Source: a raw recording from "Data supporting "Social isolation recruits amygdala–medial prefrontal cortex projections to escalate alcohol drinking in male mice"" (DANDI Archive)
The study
The authors image neurons of the basolateral amygdala or medial prefrontal cortex in male mice with a head-mounted miniscope, before or during social isolation, to ask how isolation and the amygdala-prefrontal pathway affect alcohol drinking and neural responses to alcohol and social contact.

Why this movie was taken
It is one recording of many, from a cued two-bottle session (15% alcohol versus water) before isolation; a light signals about a minute of access to water and/or alcohol. Here cue and lick times could not be aligned, so no event can be placed in the clip. Mouse Cohort16-M2-1 moves freely; basolateral amygdala neurons express GCaMP7f (brighter when a neuron is active), seen by one-photon imaging through a GRIN lens. Left: background-filtered fluorescence. Right: each pixel minus its 25th percentile in this clip, a difference and not dF/F; dark means below that baseline. The clip runs 0 to 59.7 s, 200 frames about 0.3 s apart, each averaging 3 raw frames. The stored movie looks spatially band-pass filtered; motion and bleaching were not corrected. Contrast is fixed; scale not recorded; view may be rotated or mirrored. The excerpt was not chosen for content and may be uneventful.

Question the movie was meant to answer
Which amygdala neurons, if any, change in fluorescence during a drinking session before isolation, when, and do any change together?

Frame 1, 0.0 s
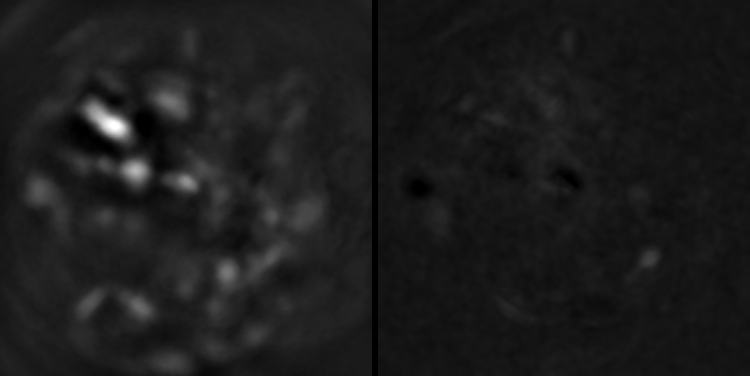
The basolateral amygdala assigns value to cues and outcomes. From other work, most of its neurons are glutamatergic principal cells that fire sparsely, held down by local interneurons, and some project to the medial prefrontal cortex. When a neuron fires a burst, calcium enters through voltage-gated channels and binds GCaMP7f, so its fluorescence climbs quickly and then decays over about a second or longer as calcium is pumped out. The session asks whether access to alcohol or water recruits particular neurons, singly or as an ensemble, before isolation; without cue or lick times, this clip can show activity but not its cause.

At the start the network looks quiet. A few dozen rounded or elongated sources, probably somata with some processes or out-of-focus cells, stand out in the filtered view, but the brightest ones barely appear in the difference view, so their brightness mostly reflects steady signal such as indicator level, resting calcium or focus, rather than a current burst. One small source away from the bright cluster sits modestly above its baseline and may be mildly active. Two spots, one near the field's edge and one central, lie below theirs, which could mean lower calcium than for most of the clip; the central spot's paired dark and light edges suggest slight tissue displacement instead.

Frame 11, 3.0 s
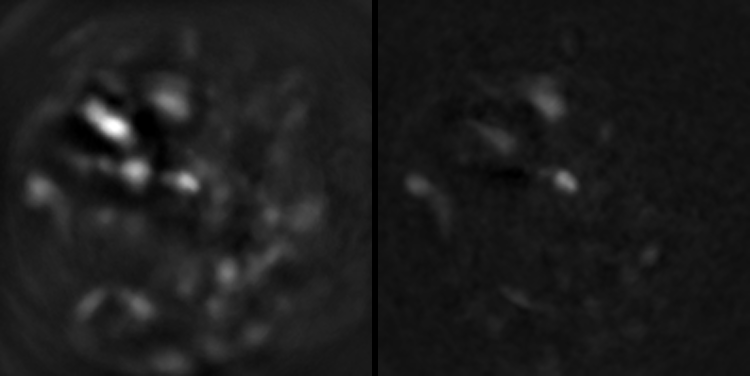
Three neurons or small groups now raise their calcium one after another rather than as one synchronous ensemble. A broad source beside the brightest cell climbs first, from about 0.9 s, and is still elevated at 3.0 s; its slow, blurred rise suggests an out-of-focus soma or overlapping cells firing repeatedly. The source near the field's edge, below baseline at the start, is clearly above it by 2.1 s and stays up, which supports the reading that its calcium was low earlier. The central source brightens last and most sharply: it shows only shifting dark and light edges through 2.1 s, is near baseline at 2.4 s, then is compact and bright at 3.0 s. That fits a burst opening voltage-gated calcium channels faster than the cell can clear the calcium.

The brightest cell's modest gain is less certain, since its streaky edges suggest tissue movement. The small source raised at the start loses only about a third of its signal, so this far-side neuron is probably clearing calcium slowly from activity before the clip. Three staggered onsets could reflect shared input or chance.

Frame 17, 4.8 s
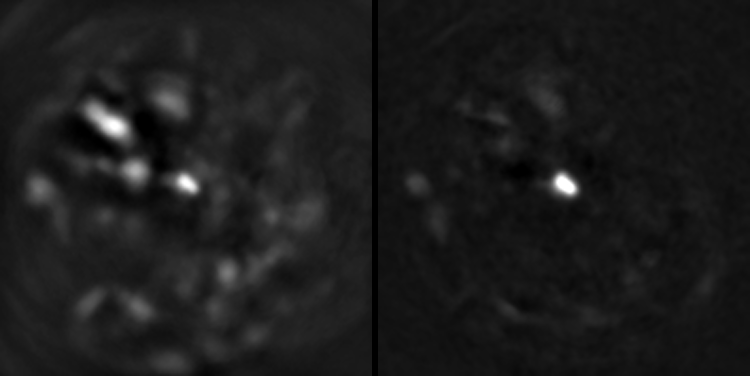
The central neuron is now the dominant active cell, and it is still accumulating calcium. It brightens steadily from 3.0 s through about 4.2 s, then stays near the top of the display range at 4.8 s, so its true peak may be hidden. A climb of well over a second outlasts GCaMP7f's response to a brief burst as known from other work, so the cell is probably firing repeatedly, with calcium entry outpacing extrusion. That revises the earlier single-burst reading.

Meanwhile the broad source and the one near the field's edge decline, probably as their firing slows and calcium is pumped out. This divergence argues against a common ensemble or a global brightness change. Local inhibition from the central cell's network is possible but untested.

The brightest cell's gain drops abruptly between 4.2 and 4.5 s, together with edge streaks elsewhere, which strengthens the case for tissue movement there rather than activity.

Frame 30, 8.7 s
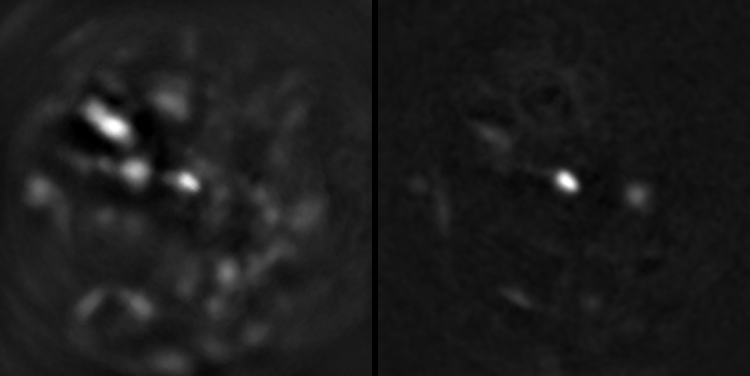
The central neuron is now clearing calcium slowly while a second neuron turns on. The central cell holds near the display limit through about 6.6 s, then its bright core narrows and dims by 8.7 s, though it stays far above baseline. A decline this gradual is slower than GCaMP7f's usual decay after a brief burst, so the cell probably keeps firing at a falling rate; a large calcium load that takes longer to pump out could also contribute.

Across from the brightest cell, on the central neuron's other side, a compact, round source is absent at 7.5 s but distinct at 8.1 s and still up at 8.7 s. That abrupt onset in place fits a soma starting to fire. It begins seconds after the central cell, so the two are not co-active from the start.

The broad source and the one near the edge fall close to baseline, completing their earlier transients. The brightest cell shows only shifting paired edges, again favouring movement.

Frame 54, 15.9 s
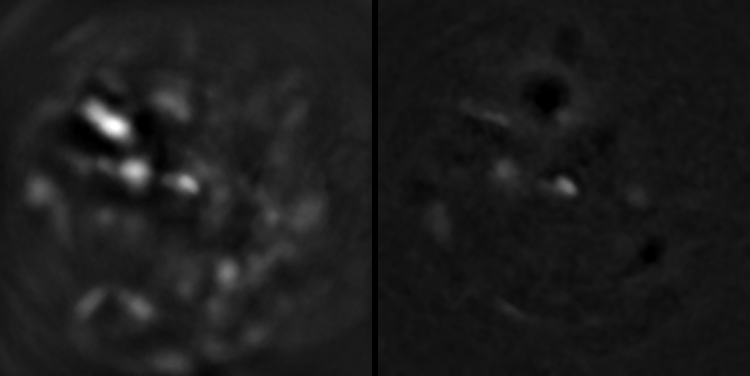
The active neurons are winding down, and the broad source beside the brightest cell settles into its least active state. The central neuron keeps dimming over the whole 7 s, fitting firing that tapers off with extrusion lagging behind. The compact neuron across from it fades to about 10.2 s, fires a second, stronger burst that peaks near 11 s, and still holds about a quarter of that gain at 15.9 s. The two overlap, but their different peaks argue against a shared burst.

The broad source sinks below baseline from about 9 s, reaches its floor by about 12 s and stays there. The far-side neuron that began the clip raised completes a slow decline and is also dark by 15.9 s. Since baseline is the clip's 25th percentile, a cell that is active for most of the clip will look dark whenever it rests. Relaxation of calcium after an earlier episode therefore explains both without any special suppression, though inhibition or lost excitatory drive could keep them quiet.

The soma between the brightest and central cells rises in two steps, near 9.5 and 14 s, and is still up at 15.9 s, probably real if mild activity. The streaks on the brightest cell and elsewhere come and go, favouring movement.

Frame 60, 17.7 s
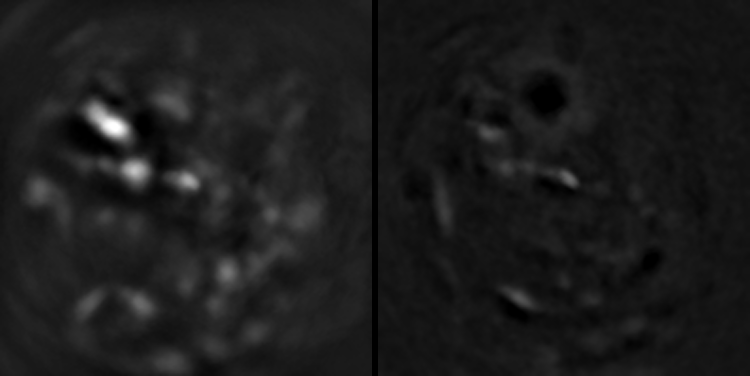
The tissue is now moving under the lens, and no neuron clearly starts a new transient. Around 16.5 s paired bright and dark edges appear on many cells at once, nearly vanish by 16.8 s, then return from 17.1 to 17.7 s with the dark side of the central neuron switched to its opposite edge. Calcium cannot enter and leave so many cells within 0.3 s, so brain displacement, probably from a head or body movement, explains this better than an ensemble burst. The apparent gains at 17.1 s in the brightest cell and the elongated sources share that onset and are not evidence of firing.

The steadier view at 16.8 s shows the underlying state: the central neuron has faded further, consistent with continued calcium clearance, while the soma between it and the brightest cell stays weakly raised. The broad source remains well below baseline through both displacements, so its low signal is not caused by these brief shifts, though lasting defocus remains possible.

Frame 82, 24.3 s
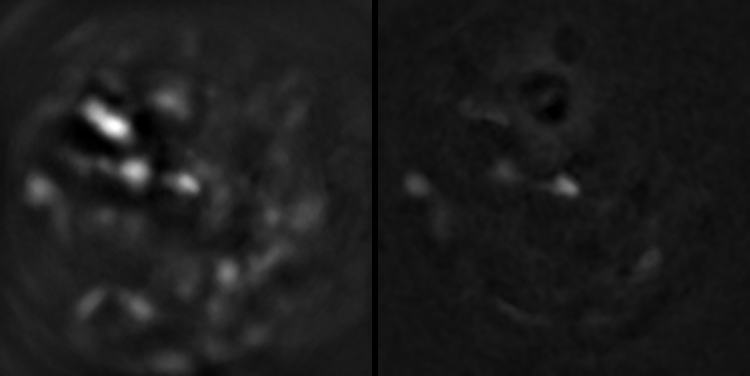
The central neuron finishes clearing its calcium, then four quiet sources rise within about a second, the clip's first sign of co-activation. The central cell dims through 21.0 s and sits mostly below baseline at 22.2 and 23.1 s, so its long firing episode has ended. The source near the field's edge turns up first, from about 23.4 s, and is clear at 23.7 s, when the far-side source also begins to recover. The central cell and a core within the broad source follow by 24.0 s. At 24.3 s the edge, far-side and central sources are above baseline, the central cell most clearly, while the broad source's core has just reached it inside a still dark surround.

A shared excitatory input or release from inhibition could recruit these cells together, with the small lags set by each cell's threshold or indicator. Tissue movement is an alternative, because the streaks beside the brightest cell and on the elongated sources change at the same time. However, the rises build over several frames as filled, compact bodies in separated places, while steadily bright sources elsewhere keep their level and a small patch beyond the broad source stays dark. That favours firing over a focus shift or a uniform brightness change.

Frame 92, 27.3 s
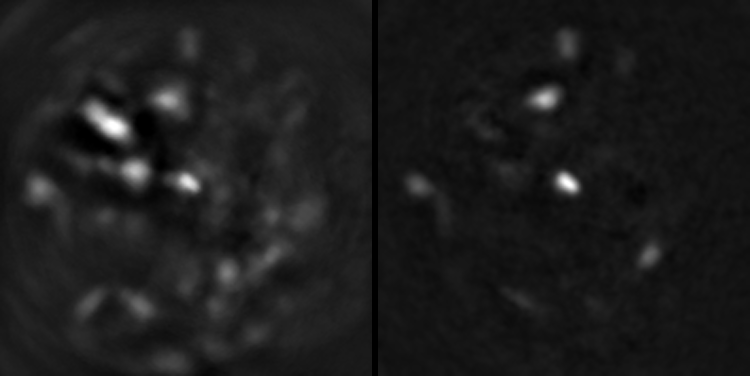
The central neuron has entered a second long episode, and the co-activation that began near 24 s proves to be real. Its calcium climbs from 24.0 s to near the display limit by 25.8 s, then dims only slightly by 27.3 s. This persistence in place supports firing over a focus shift. Within the broad source, a compact core brightens steadily over the whole interval while its surround stays dark until about 26.7 s, so this is probably one soma becoming active beside or above less active, out-of-focus tissue. The edge source holds most of its gain, and the far-side source, though weaker, stays above its earlier level, so none of the four was a passing flicker.

Other cells join later. The patch beyond the broad source, still low at 25.8 s, rises from 26.1 s and is clearly active by 26.4 s, together with a fainter neighbour; this pair could share input. From 27.0 s the far-side and edge sources rise again together, the far-side one much more strongly.

Recruitment therefore comes in small clusters rather than one by one or all at once. Shared excitation or lifted inhibition could produce this, though independent firing remains possible.

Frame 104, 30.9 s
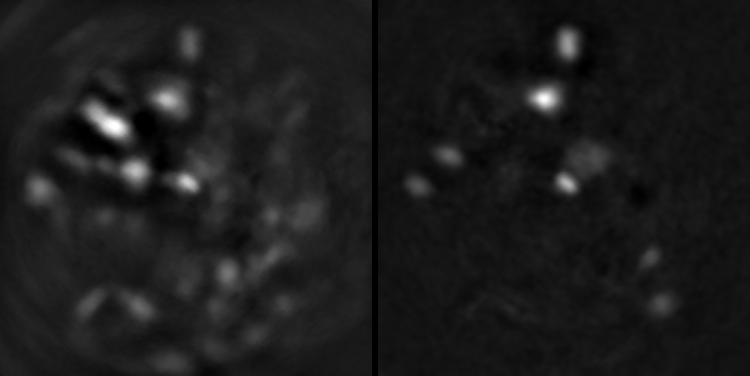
The network shifts from one leading neuron to another, then several more cells switch on almost together. The central neuron's calcium falls steadily from 27.9 s, so its second episode is tapering, while the core of the broad source climbs by about 28 s and stays close to the display limit, probably through continued firing. The far-side source peaks near 27.6 s and then fades. The edge source continues the rise it began with it, reaching its own highest level near 28 s, and then declines slowly, so these two neurons were probably driven at about the same time.

A new elongated source between the edge source and the brightest cell switches on at 30.3 s, as the patch beyond the broad source starts a second and larger rise. At 30.6 s a large diffuse source appears beside the central neuron and another lights up beyond the far-side source. All four are still gaining at 30.9 s. The diffuse one is probably an out-of-focus soma or neuropil.

These onsets fall within about 0.3 s, occur without widespread paired edges, and come while the central neuron dims, making movement or a global brightness change unlikely. Shared excitatory input or disinhibition is plausible, but one coincidence does not establish an ensemble.

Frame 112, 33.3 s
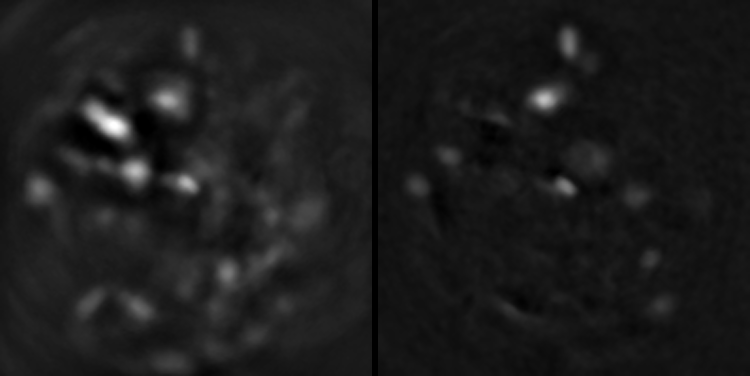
The cells recruited near 30.6 s wind down together, while a neuron seen earlier fires again. The patch, the elongated source, the diffuse source and the one beyond the far-side cell each lose about a third or a little more of their signal by 33.3 s, the broad source's core leaves the display limit, and the central neuron keeps dimming. This fits firing that tapers while calcium extrusion catches up. The diffuse source declines in step with the compact cells, so a passing movement artifact is unlikely.

Beyond the central and diffuse sources, the compact neuron that fired near 8 and 11 s lies below baseline through about 32.4 s, then rises from 32.7 s and stands clearly above it at 33.0 and 33.3 s. Because it starts from such a low level, this gain is nearly as large as its first transient, although it looks faint against the baseline. A faint neighbour of the patch switches on in the same two frames, so the two may share input. The broad source's core also spreads to one side at 33.0 s, perhaps an adjacent cell starting to fire. Movement streaks on the brightest cell build until 32.4 s but nearly vanish at 33.0 s, when these gains are present, which favours activity.

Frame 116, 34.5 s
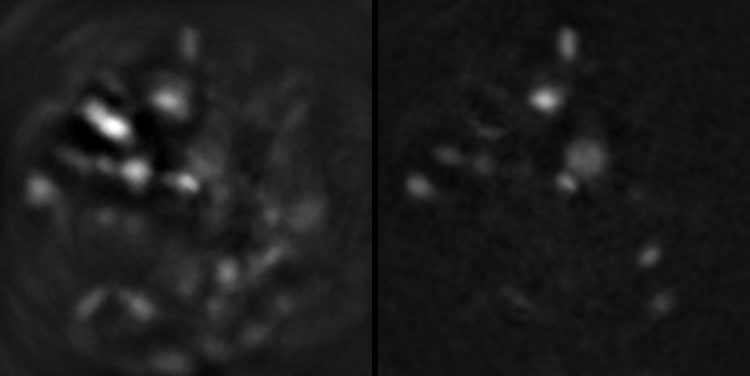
The diffuse source beside the central neuron starts a second rise, and several separate neurons join it while the central one keeps clearing calcium. It holds faintly through 33.9 s, then brightens at 34.2 and again at 34.5 s as a filled, round body. This favours one out-of-focus soma resuming firing over neuropil spread between cells, and the opposite course of its close neighbour argues against shared fluorescence or a brightness change.

The edge source and the far-side source turn up in the same two frames and are clearly raised by 34.5 s, when a small source also switches on between the elongated source and the soma next to the brightest cell. The streak on the brightest cell and the dark rim of the central neuron shift over the same interval, but the gains are filled bodies at opposite sides of the field, and other steadily bright sources do not change. Near-joint recruitment is therefore more likely than displacement. The edge and far-side neurons have now risen together three times, including near 24 and 27 s, which hints at shared input without proving it.

The compact neuron is dimming again and the patch's faint neighbour has faded, so that activity was brief. The broad source's core and the patch dim only slowly.

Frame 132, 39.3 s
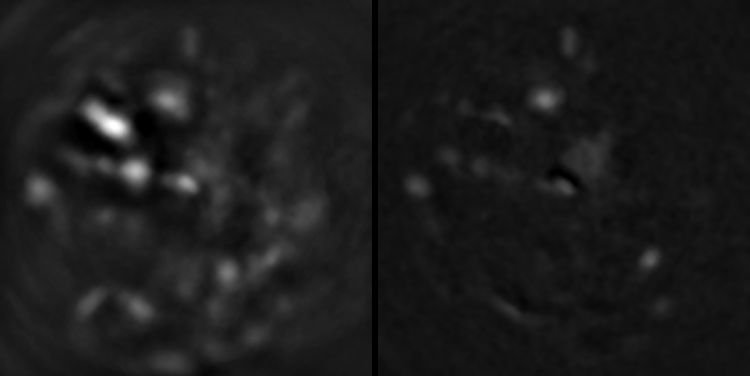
The neurons recruited near 34.5 s reach their peaks and then clear calcium, while a further small group switches on near 36 s. The far-side source peaks near 35.5 s and then dims over several seconds. The small source beside the elongated one peaks at 34.8 s and also declines slowly in place, so both were firing rather than displaced.

By 36.0 s the patch's faint neighbour is active again, then fades through 38.4 s. The diffuse source is still round at 35.4 s, but by 36.0 s it has two extensions: a compact, elongated one pointing away from the central neuron, which is the stronger, and a weaker, blurred one on its other side. The strong extension loses half its signal in about 2 s, the round body in about 4 s. This weakens my single-soma reading: adjacent cells, partly out of focus, probably joined in, though calcium filling dendrites is possible. All three newcomers rise within about 0.6 s, so a shared drive is plausible.

The broad source's core, the patch and the edge source decline gradually, fitting tapering firing with calcium extrusion catching up. The central neuron was already weak when a sharp dark edge appears along it at 39.3 s, alongside new streaks on the brightest cell and an elongated source. That marks tissue displacement, not sudden inhibition.

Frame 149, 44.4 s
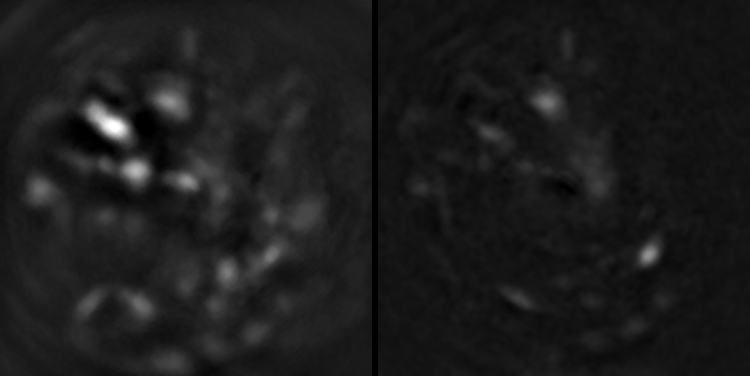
The active neurons finish a slow decline, then two of them probably fire again. From 39.3 s the core of the broad source, the edge source and the diffuse source fade together, fitting sparse firing with calcium being pumped out, while the patch changes little. The compact neuron beyond the diffuse source gives one small, brief transient near 39.6 s that no other source clearly shares. The central neuron's paired edges strengthen, weaken and return as the tissue shifts, but at 43.5 and 44.4 s it is dark with hardly any bright edge, so its second episode has probably ended.

The broad source's core turns up from about 43.5 s and the far-side source from 43.8 s, both climbing as compact bodies through 44.4 s. At 44.4 s a small rounded spot also appears within the diffuse signal beside the central neuron, where the blurred extension lay at 36 s, so it is probably a separate cell. Streaks return on the brightest cell and the lower elongated source, so movement contributes. However, similar streaks at 41.1 s came without these gains, and the two climbs began before the strongest streaks, which favours renewed firing. Shared input is possible, but the edge source, which earlier rose with the far-side one, stays low, so recruitment is selective.

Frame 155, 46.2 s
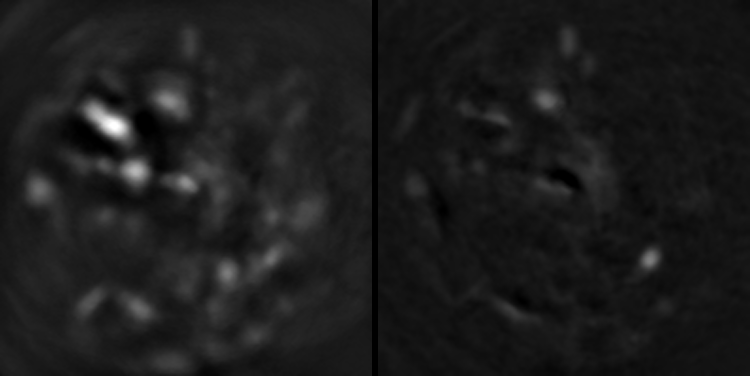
The two neurons that rekindled near 44 s really were firing, and both are now starting to clear calcium. The far-side source stays compact and bright after most of the movement streaks fade at 44.7 to 45.3 s, then loses about a quarter of its signal by 46.2 s. Its persistence in place favours a burst or short train of spikes followed by slow extrusion. The broad source's core peaks at 44.7 s and fades gradually over the same interval.

The spot at the lower end of the diffuse signal beside the central neuron peaks at 44.7 s and then weakens, while the round body above it hardly changes. A separate cell, partly out of focus, fits this better than neuropil shared across the whole patch of signal. The patch's faint neighbour reappears at 44.7 s, as it did when this spot first lit up near 36 s, so the two may share input, although two coincidences are weak evidence. The patch itself roughly doubles its faint signal near 45.6 s.

The central neuron is near baseline in the steadier view at 45.3 s, supporting an ended episode. Its sharp dark and light edges at 45.9 and 46.2 s arrive with streaks on the brightest cell and the lower elongated source, marking renewed tissue displacement rather than inhibition.

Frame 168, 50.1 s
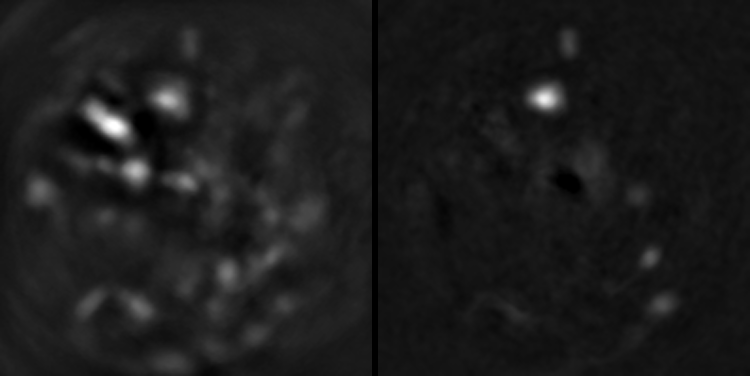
The neuron at the core of the broad source starts another sustained firing episode, and other cells join at different times. Its calcium keeps falling until about 47.7 s, then climbs from about 48.3 to 50.1 s as a compact body. It still rises once the movement streaks have nearly gone, so firing explains it better than displacement. Such a gradual climb suggests repeated spikes adding calcium faster than it is pumped out.

The compact neuron beyond the diffuse source goes from below baseline at 47.4 s to well above it at 48.0 s, peaks near 48.4 s and then fades. Measured from its starting level this transient is as large as its first, near 8 s, so it is a repeatedly active cell. The source beyond the far-side source, first seen at 30.6 s, switches on between 49.2 and 49.5 s and persists. The patch gains a little in the same frames, as it did when that source first lit up, while the far-side cell itself stays nearly level. These courses favour selective recruitment over one shared burst.

The central neuron stays dark at 49.5 and 50.1 s without a bright edge, so displacement is not the whole explanation. Its signal is about a tenth below the level it held before its first two episodes, which could mean less resting calcium or firing, or a slight loss of focus.

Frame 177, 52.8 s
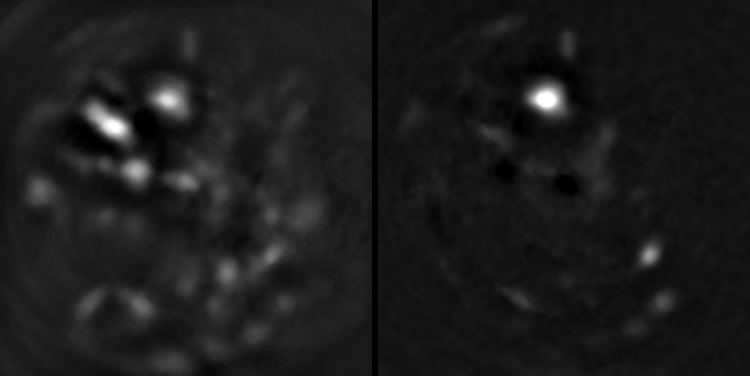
The neuron at the broad source's core is deepening its firing episode, and the far-side neuron joins it with a new burst. The core reaches the display limit by 50.7 s, pauses there until about 51.6 s, then gains again as the clipped area spreads through 52.8 s. It is probably still firing faster than extrusion can keep up, and its true peak may be hidden. The far-side source, still clearing calcium until about 50.7 s, climbs from 51.3 s to a peak near 52.5 s as a compact body. The source just beyond it peaks at 51.0 s and then dims, so recruitment remains selective even between neighbours. At 52.8 s a narrow source alongside the diffuse signal, where the strong extension lay at 36 s, begins to brighten.

The compact neuron beyond the diffuse source returns almost to baseline, and the central neuron stays in its low-calcium state. A dark spot also deepens on the soma between the brightest and central cells, exactly where that soma was raised between 9 and 20 s. It follows a slow decline rather than a sudden edge, so the cell has probably just returned to its resting level, although streaks on the brightest cell show that small shifts contribute. The broader streaking at 52.8 s is probably movement too.

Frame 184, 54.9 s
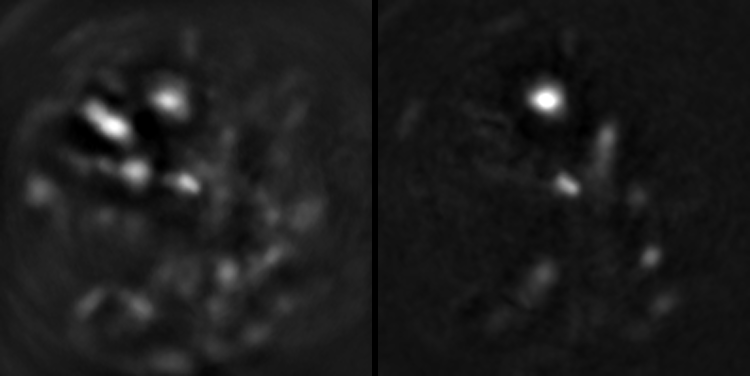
The central neuron leaves its long low-calcium state and starts a third episode, together with several other cells. It is dark through 53.7 s, reaches baseline by 54.0 s, then brightens as a filled body through 54.9 s. This steady gain, while streaks on the brightest cell weaken, favours renewed firing as excitation returns or inhibition lifts. The compact neuron beyond the diffuse source jumps in one step at 54.3 s. The soma next to the brightest cell loses its dark spot in the same frame, is briefly above baseline at 54.6 s and then falls back, which fits a short transient better than a shift. A blurred source between the central neuron and the lower elongated source appears by 54.0 s and grows to 54.6 s. Four separate sources thus turn up within about half a second.

The narrow source alongside the diffuse signal leads them: it climbs steeply from 52.8 s, peaks around 53.4 to 53.7 s, then fades while its fainter lower neighbour persists. Both lie where the extensions appeared near 36 s, so these are probably separate cells firing again, with a soma and its process still possible.

Meanwhile the far-side source and the patch dim, and the broad source's core stays saturated but narrows slightly, so recruitment is selective. Shared input remains a guess.

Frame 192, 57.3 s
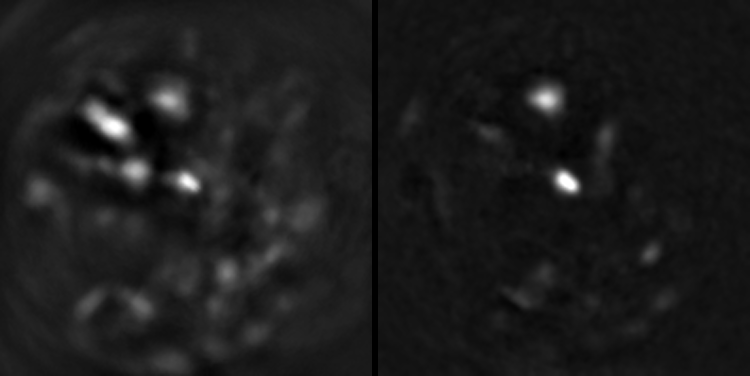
The central neuron's third episode is real firing, and it takes over as the leading cell while the broad source's core begins to clear calcium. The central cell keeps climbing to about 56.7 s, reaches the display limit from 55.8 s, and stays bright and compact through 57.3 s. That persistence favours repeated spiking over a small shift. The core's saturated centre shrinks quickly from about 55.8 s and is gone by 56.7 s, fitting slowing firing with extrusion catching up.

This handover reverses the one near 28 to 30 s. Competition through shared local interneurons is possible, but both cells gained calcium together around 25 s and faded together after 33 s, so strict mutual inhibition is unlikely.

The narrow source beside the diffuse signal, the blurred source near the lower elongated one and the far-side source all dim, and the compact neuron beyond the diffuse source returns nearly to baseline. Most cells that joined near 54 s therefore fired only briefly, although they started close together; only the central neuron kept going. The brightest cell's faint gain comes with a streak on the lower elongated source, so movement probably explains it.

